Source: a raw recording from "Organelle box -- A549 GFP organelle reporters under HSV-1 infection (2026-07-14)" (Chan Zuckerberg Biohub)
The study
Live A549 human lung adenocarcinoma cells, each well carrying one GFP-tagged organelle marker, are left uninfected or infected with mCherry-tagged herpes simplex virus 1 (HSV-1) at MOI 3 and imaged every 3 h on a spinning-disk confocal.

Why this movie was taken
It is one of 32 infected fields (wells C6, D6) for this marker, alongside 17 uninfected fields (wells A6, B6); it was not chosen for what it shows. Four panels of one field: top left, GFP-tagged ATP1B3 (plasma membrane marker), maximum projection that may not span the cells' whole depth; top right, label-free phase, one plane; bottom left, the virus's mCherry, which fills infected cells, one plane; bottom right, Hoechst (DNA), one plane. Six frames, at 0, 3, 6, 9, 12 and 15 h after virus was added; 0.351 µm per pixel. Fluorescence is shown with fixed contrast and gamma 0.7, and the brightest parts can saturate. Bleaching, drift and focus are not corrected. Cells can move, divide or detach unseen between frames.

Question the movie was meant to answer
Do the ATP1B3 signal, cell shape, nuclei and viral mCherry change over 15 h after HSV-1 is added, and if so, when and in which cells?

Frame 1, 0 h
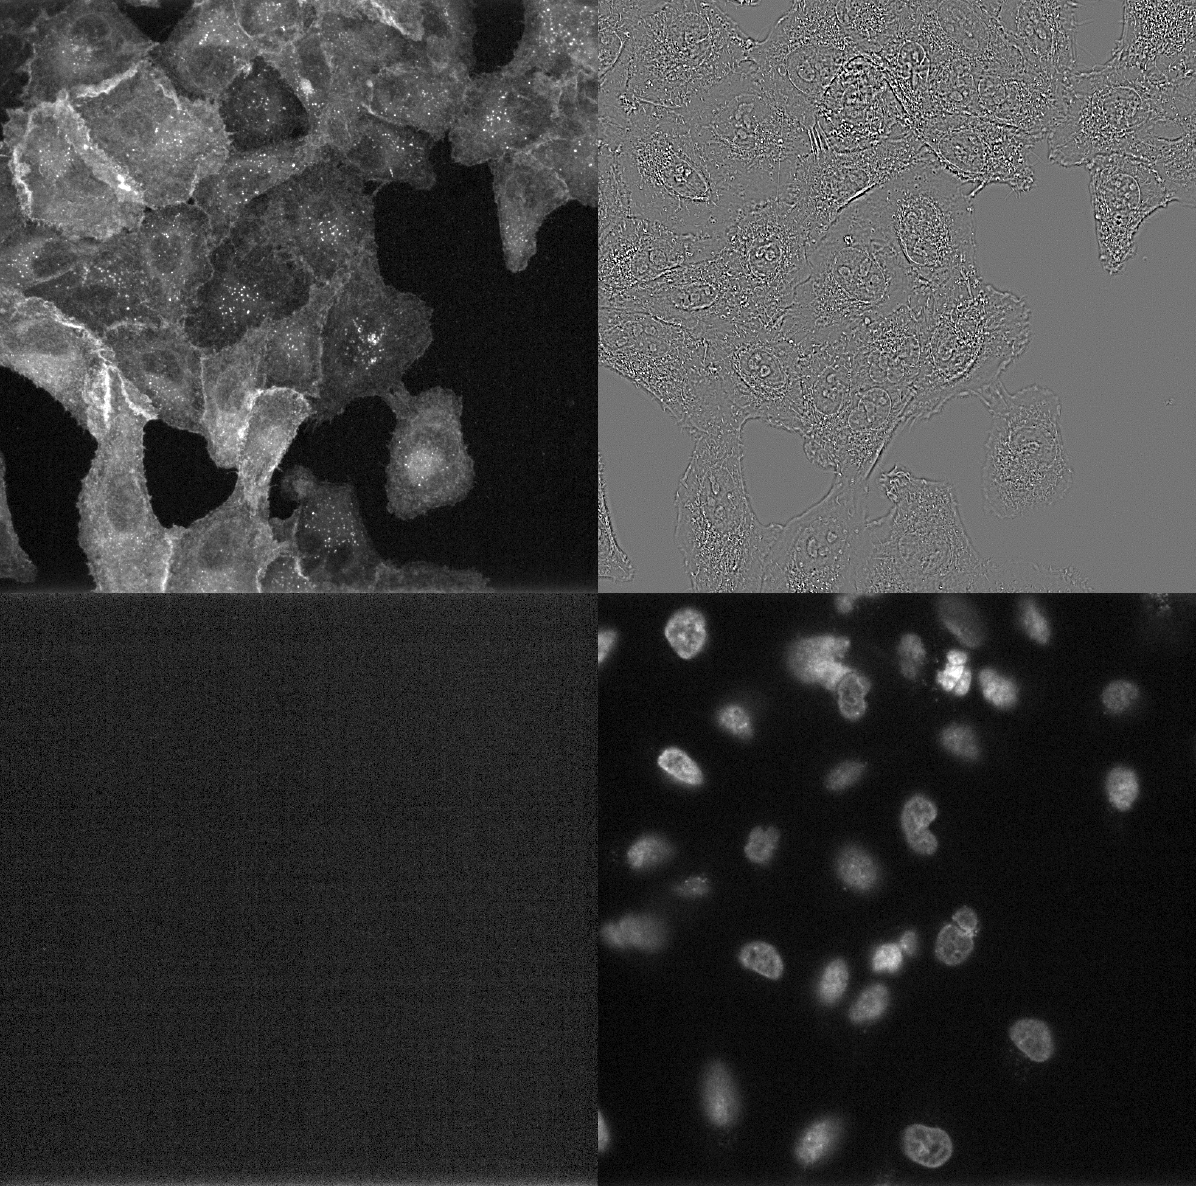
These A549 cells form a flat epithelial sheet with open gaps, and GFP marks ATP1B3, the β3 subunit of the Na⁺/K⁺-ATPase. In other work, β subunits help the catalytic α subunit fold, leave the ER and reach the plasma membrane, where the pump maintains the ion gradients that set cell volume and membrane potential. Here ATP1B3 covers the cell surfaces, extends into fine spikes at free edges, and is brightest along some cell borders, where apposed, overlapping or ruffled membranes probably stack in the projection. Bright puncta, clustered near the nucleus in several cells, are probably endosomes, lysosomes or secretory carriers. Neighbours differ in brightness, so expression was uneven before any viral effect.

HSV-1 is known to fuse with the cell, send its capsid to the nucleus and express its genes in a cascade; the nucleus then becomes the site of viral DNA replication. At MOI 3, about 95% of cells should receive virus if the titre holds. No mCherry rises above background yet, as expected before viral gene expression. The cells remain spread, with clear nucleoli, and most nuclei are oval with textured chromatin. A few are lobed or compact and bright, so abnormal nuclei alone will not indicate infection later.

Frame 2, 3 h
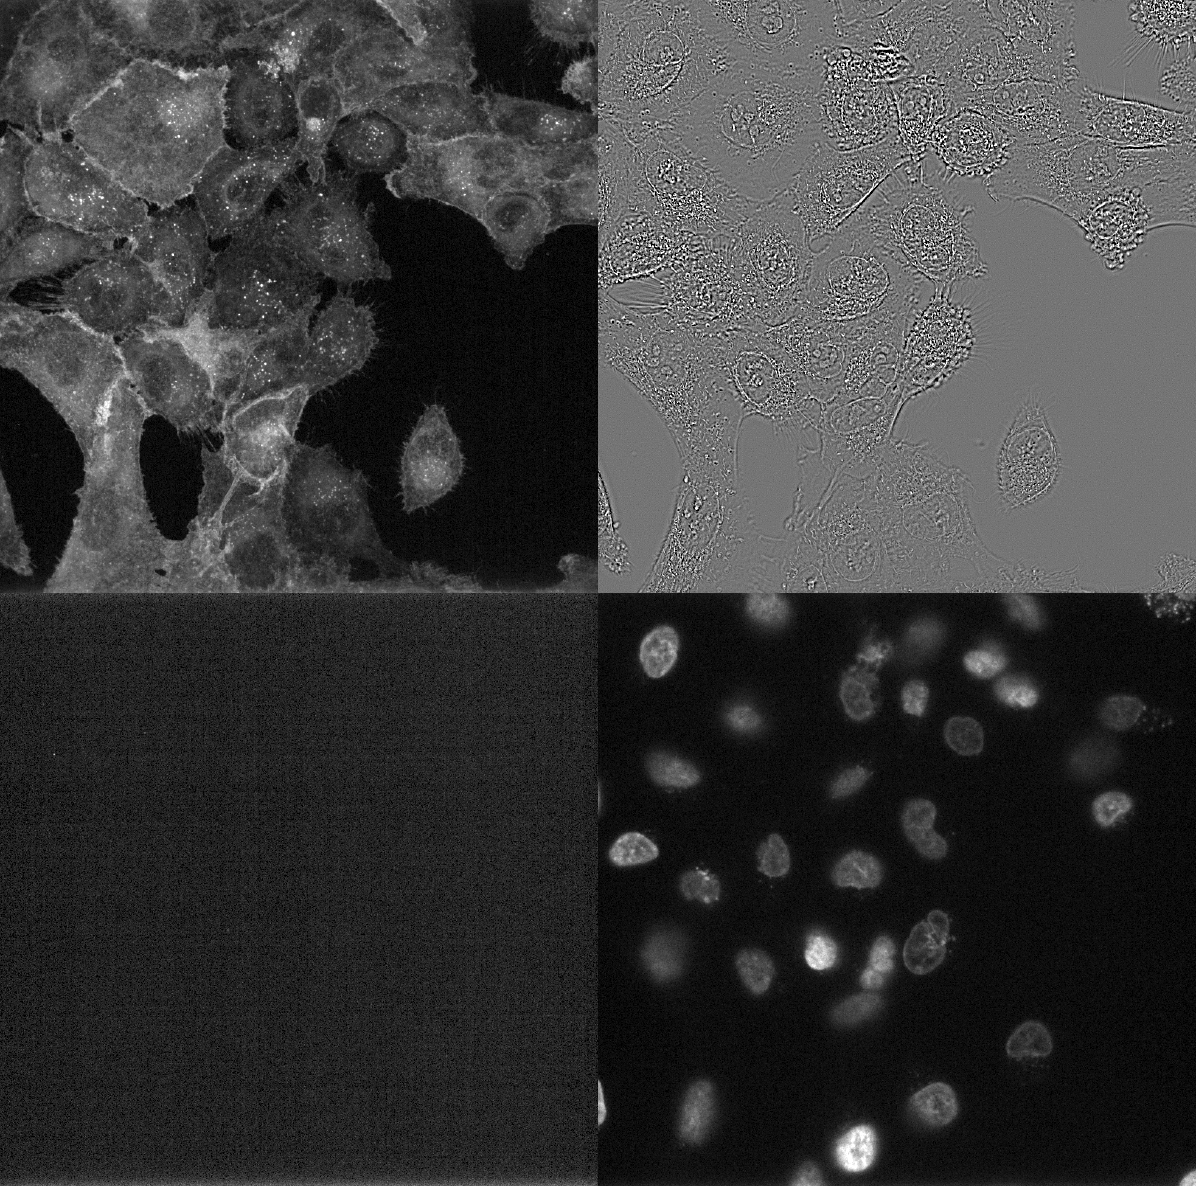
Several cells are now pulling in their margins and loosening contact with neighbours, while others stay spread, so the change is uneven. At the sheet's free edge, a cell that had a broad lamella has narrowed and is fringed with long ATP1B3-positive spikes, probably retraction fibres left where adhesions hold as the edge withdraws. Small gaps crossed by similar strands have opened between cells, and the lone cell has lost its link to the sheet and shrunk to a spindle, giving up about 40% of its spread area. Lower cells instead spread into a gap, so ordinary migration is also at work and total cell cover is unchanged.

No clear mCherry rises above background. Uninfected sheets gain cover over this interval, which favours an early effect of virus on actin and adhesion. But another infected field also still spreads, so inoculation stress or local variation could explain these few cells. ATP1B3 remains at surfaces and in puncta, only slightly dimmer overall. A few nuclei, including the lone cell's and a bilobed one in the retracted edge cell, show a sharper Hoechst rim and dimmer interior, possibly early chromatin margination, though uninfected cells include some similar nuclei and a focus shift could contribute.

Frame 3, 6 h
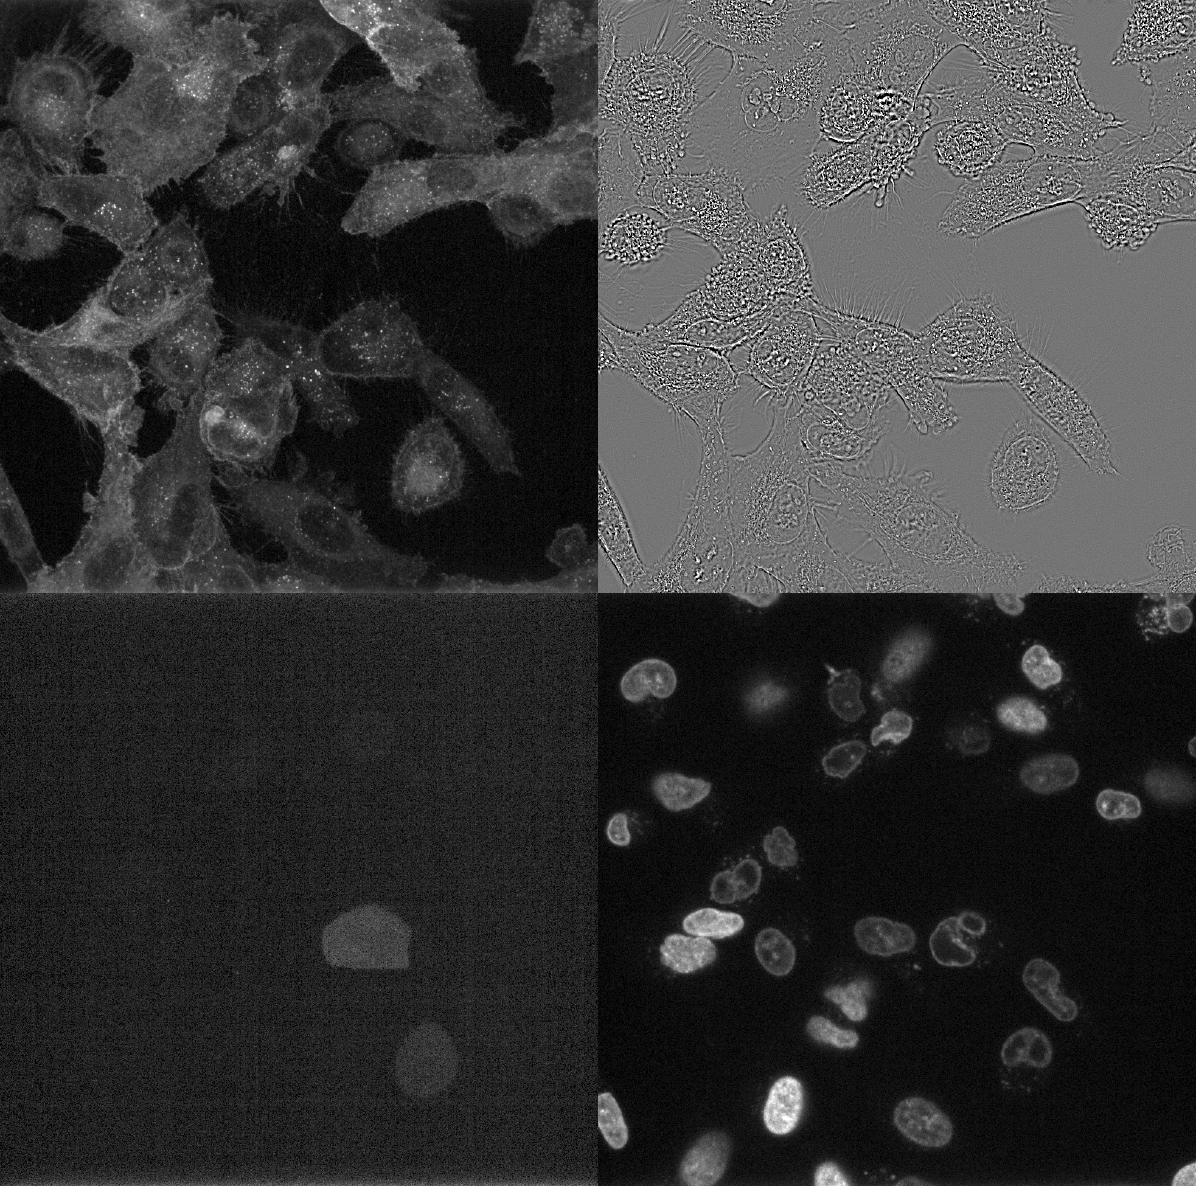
Two cells have clearly crossed into detectable viral gene expression: mCherry now fills the free-edge cell with the lobed nucleus and, at about half that level, the lone cell. A trace, near a tenth of the edge cell's, is just emerging in at least two more, a round cell and a narrowing cell beyond the new gap. The two brighter cells had sharp Hoechst rims at 3 h and now show dark interior areas bordered by DNA. That strengthens the margination reading; growing viral replication compartments probably displace host chromatin, although nucleoli also exclude Hoechst. The narrowing cell has a rimmed nucleus too, so rims appear while the reporter is still near its detection limit.

The sheet has also broken apart. A wide gap has opened through its middle as cells narrowed and pulled away, leaving fine ATP1B3-positive strands, probably retraction fibres. Most retracting cells lack clear mCherry, but uninfected sheets instead close their gaps by this time, so infection still below detection, or a signal from infected neighbours, is more likely than ordinary migration. The lone cell has gone from spindle to ovoid.

ATP1B3 persists at surfaces and in puncta, including in both bright cells. The bright contact lines are fewer, partly because membranes that were pressed together have separated. Yet signal across the cells has fallen by nearly half since 0 h, against 15–27% in uninfected fields, so bleaching alone doesn't explain it and less surface ATP1B3 is possible.

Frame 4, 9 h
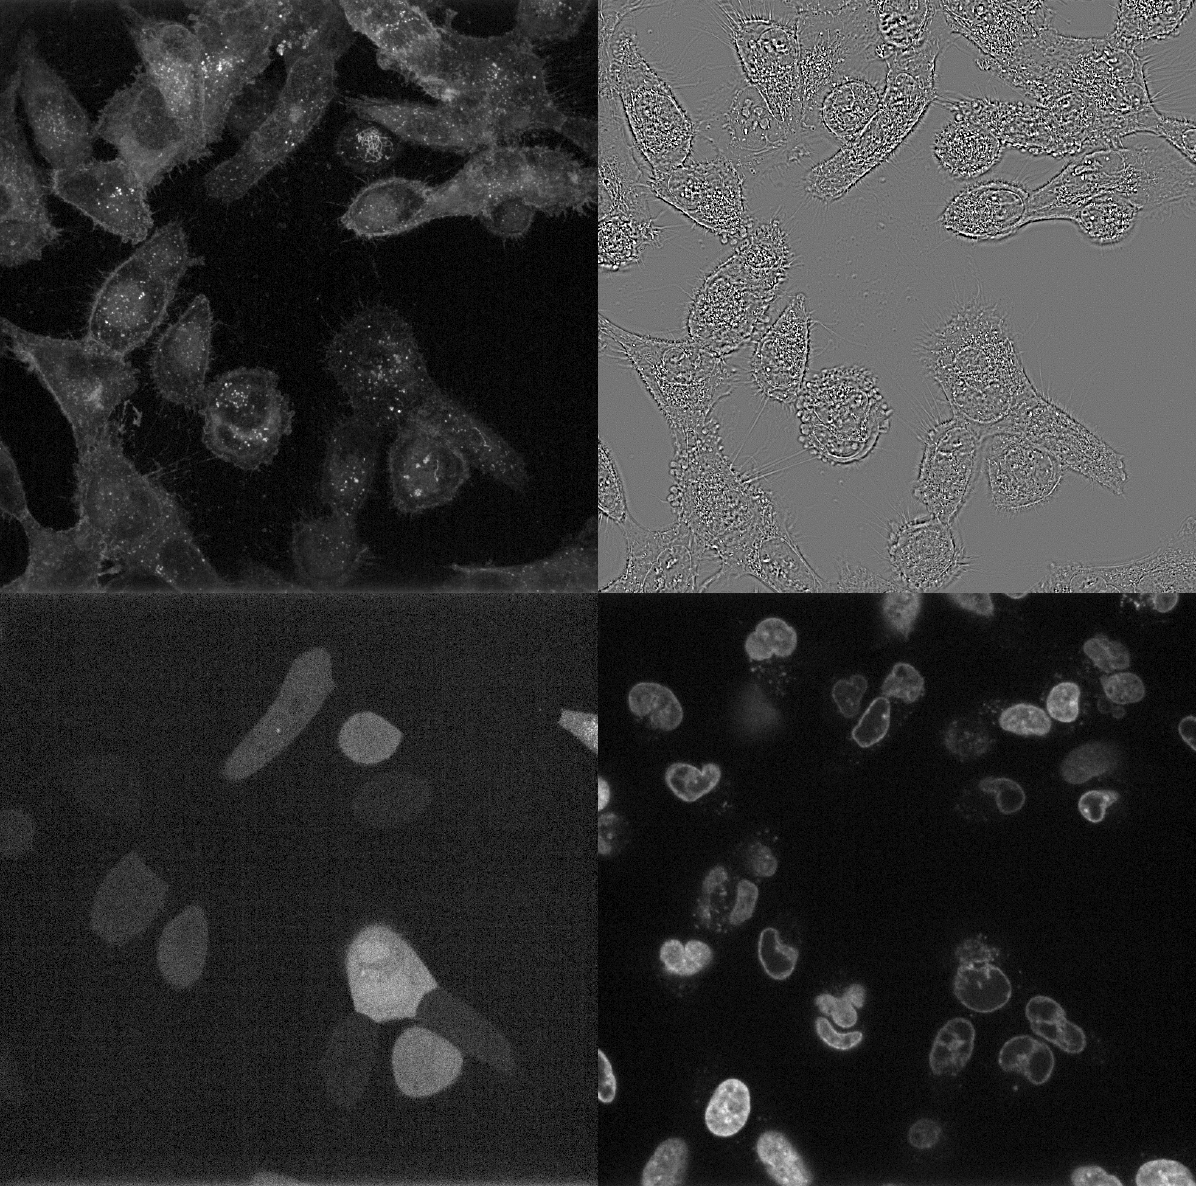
Viral gene expression is now spreading asynchronously: about a dozen cells have detectable mCherry. The edge cell is clearly brightest, while the lone cell is only a little ahead of the round cell beyond the gap and a cell at the field's border, so some later starters are catching up quickly. Infection at MOI 3 gives cells unequal doses and start times, and in other cells onset varied by more than 3 h even at MOI 5 (PMC5671993). Most new positives are therefore probably delayed first infections, though spread from neighbours can't be excluded.

Nuclear remodelling advances with the reporter. The edge cell's main nucleus is now swollen and round, with a thin DNA rim around a dark interior. A newly positive cell across the gap went from textured chromatin to a hollow nucleus within 3 h, probably as replication compartments expanded. The spindle neighbour's bilobed nucleus is also rimmed, and its mCherry is still faint. Lower spread cells keep textured nuclei without clear mCherry.

Cells continue to narrow and separate, but a strongly rounded, blebbed cell beside the gap remains mCherry-negative, so shape doesn't simply follow reporter level. ATP1B3 puncta stand out more in several cells, and form a tangled network over the nucleus of the bright round cell, while surface signal dims. Signal is down by nearly 60% since 0 h, against 19–41% in uninfected fields, so bleaching explains only part; internalisation, reduced delivery or thinner membrane overlap could supply the rest.

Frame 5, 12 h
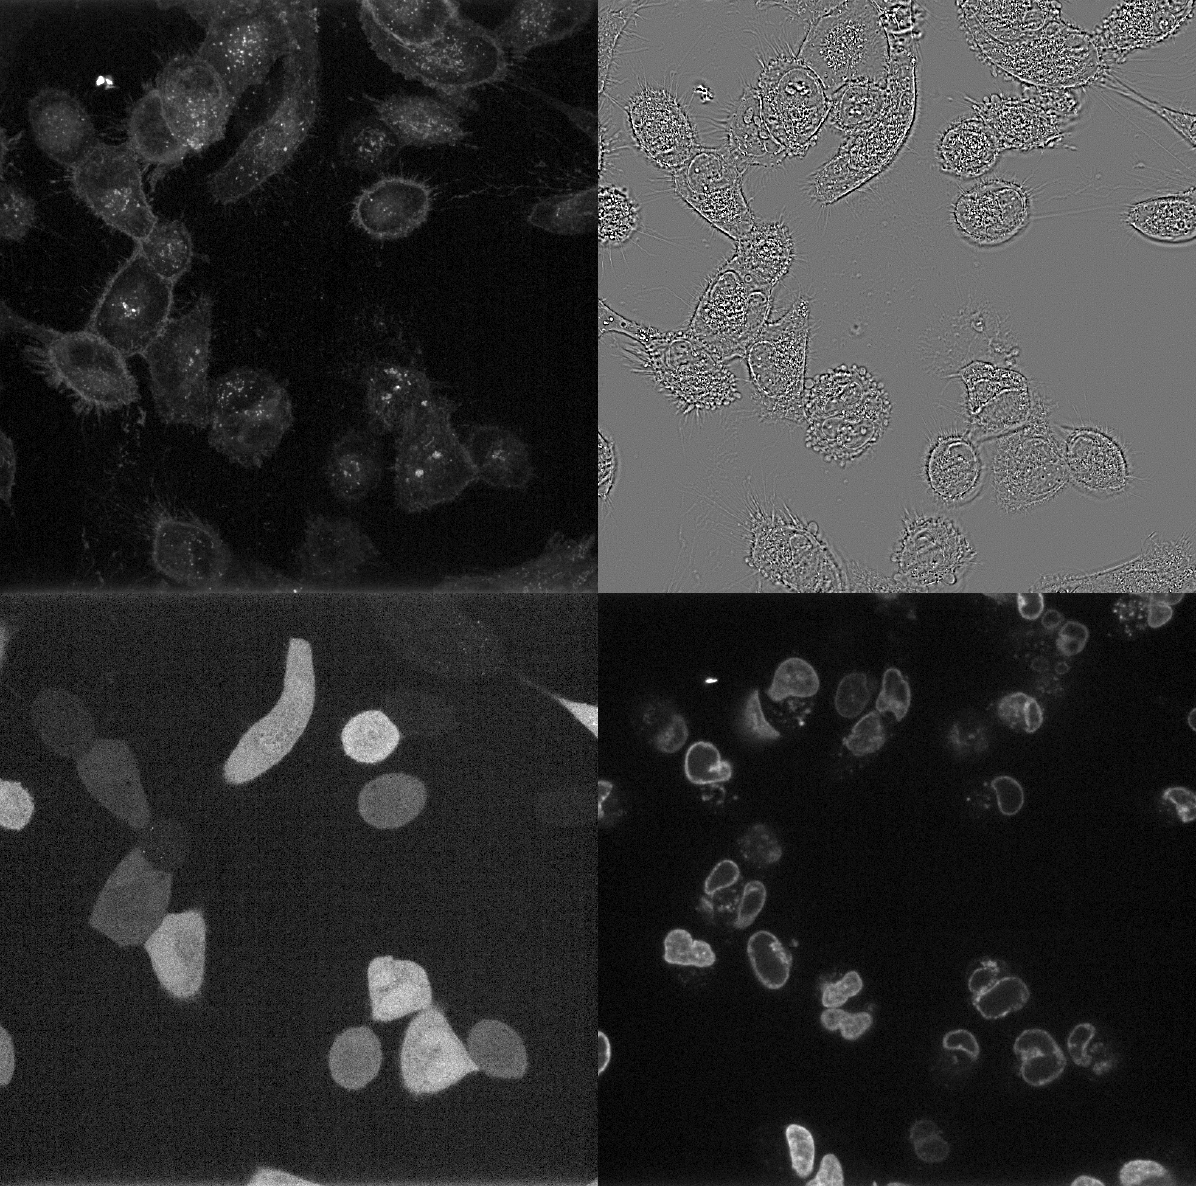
Viral expression is now mostly building up in cells already infected, with a few faint newcomers. The edge cell has slowed, gaining about a third, but the lone cell has roughly doubled. The elongated cell and its round neighbour have risen about threefold and the spindle cell across the gap about fourfold, so they have closed much of the difference. Fainter mCherry has also risen along the chain of cells to the left. One of these replaced its notched nucleus with a swollen DNA rim around a dark interior, probably displaced by replication compartments.

The sheet also makes its largest retreat. Cover falls from about 64% to 50% as the broad lower cells, textured and mCherry-negative at 9 h, pull in or leave, exposing bare substrate and a compact cell fringed with retraction fibres that is still negative. Both neighbours of the first pair have rounded up, and the edge cell has shrunk, leaving membrane remnants. Yet the formerly ovoid lone cell is now angular and the spindle cell has broadened, so rounding is not one-way. The blebbed cell beside the gap stays mCherry-negative with two lobed, unhollowed nuclei, suggesting stress or a stalled infection.

ATP1B3 is dim at the surface of several bright cells, with perinuclear clusters, while many weaker cells keep clear outlines. That fits reduced surface delivery or increased internalisation, though rounding also sharpens outlines.

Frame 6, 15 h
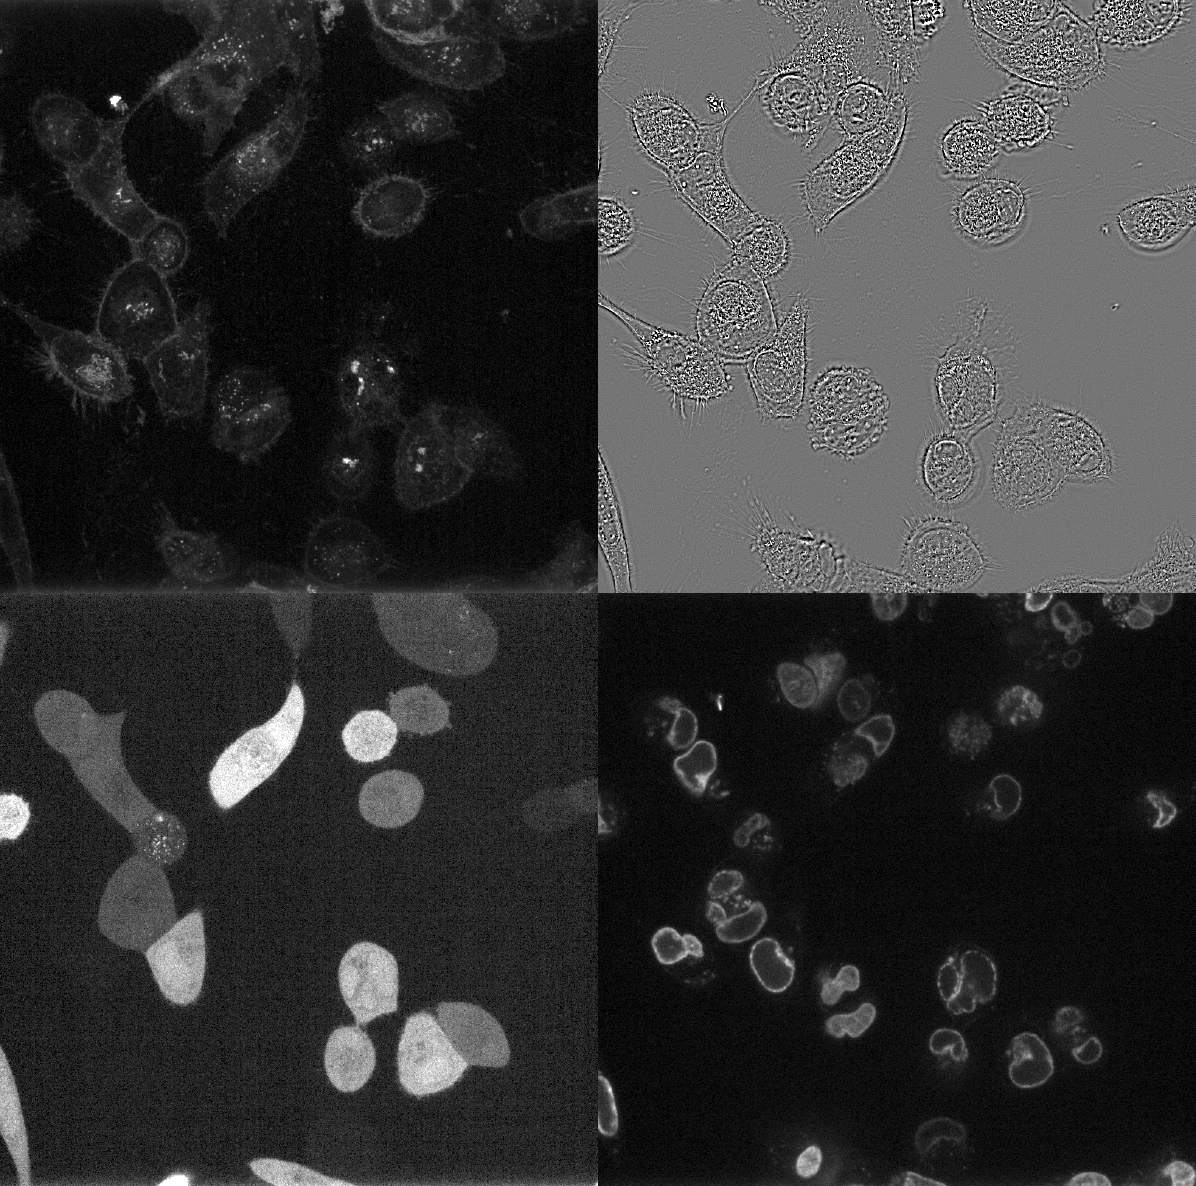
Late-starting infections are still coming on while the earliest slows. The edge cell has plateaued and the lone cell gains only about a quarter. The elongated cell, now shorter, has about doubled and overtaken both. The broad overlapping cells at the sheet's edge and the round cell's neighbour have gone from near background to clear mCherry. The upper chain cells and a small one catch up with the chain's largest cell, which barely changes. The small chain cell has gained mCherry puncta, perhaps reporter held in lysosomes or virus-related assemblies.

The edge cell's nucleus now has a beaded, broken-looking DNA rim. Elsewhere, late HSV-1 opens capsid-sized gaps in marginated chromatin (PMC5378911), which could explain it, though one plane can't show breaks in the envelope. A spiky cell beside the chain has gone from a lobed, DNA-filled nucleus to a hollow, rimmed one with only a trace of mCherry, and a round cell near the field's lower edge pairs a hollow nucleus with a similar trace. Remodelling can thus be far advanced while reporter is barely detectable. The blebbed cell still shows neither.

ATP1B3 has condensed into brighter perinuclear clusters in the edge cell and its lower neighbour, where their peak has risen about threefold, suggesting retained or internalised protein. The spiky cell has a cluster too, and keeps a bright outline, so clustering doesn't track reporter level. Fading or thinner overlap may dim surface signal, but would not build clusters.

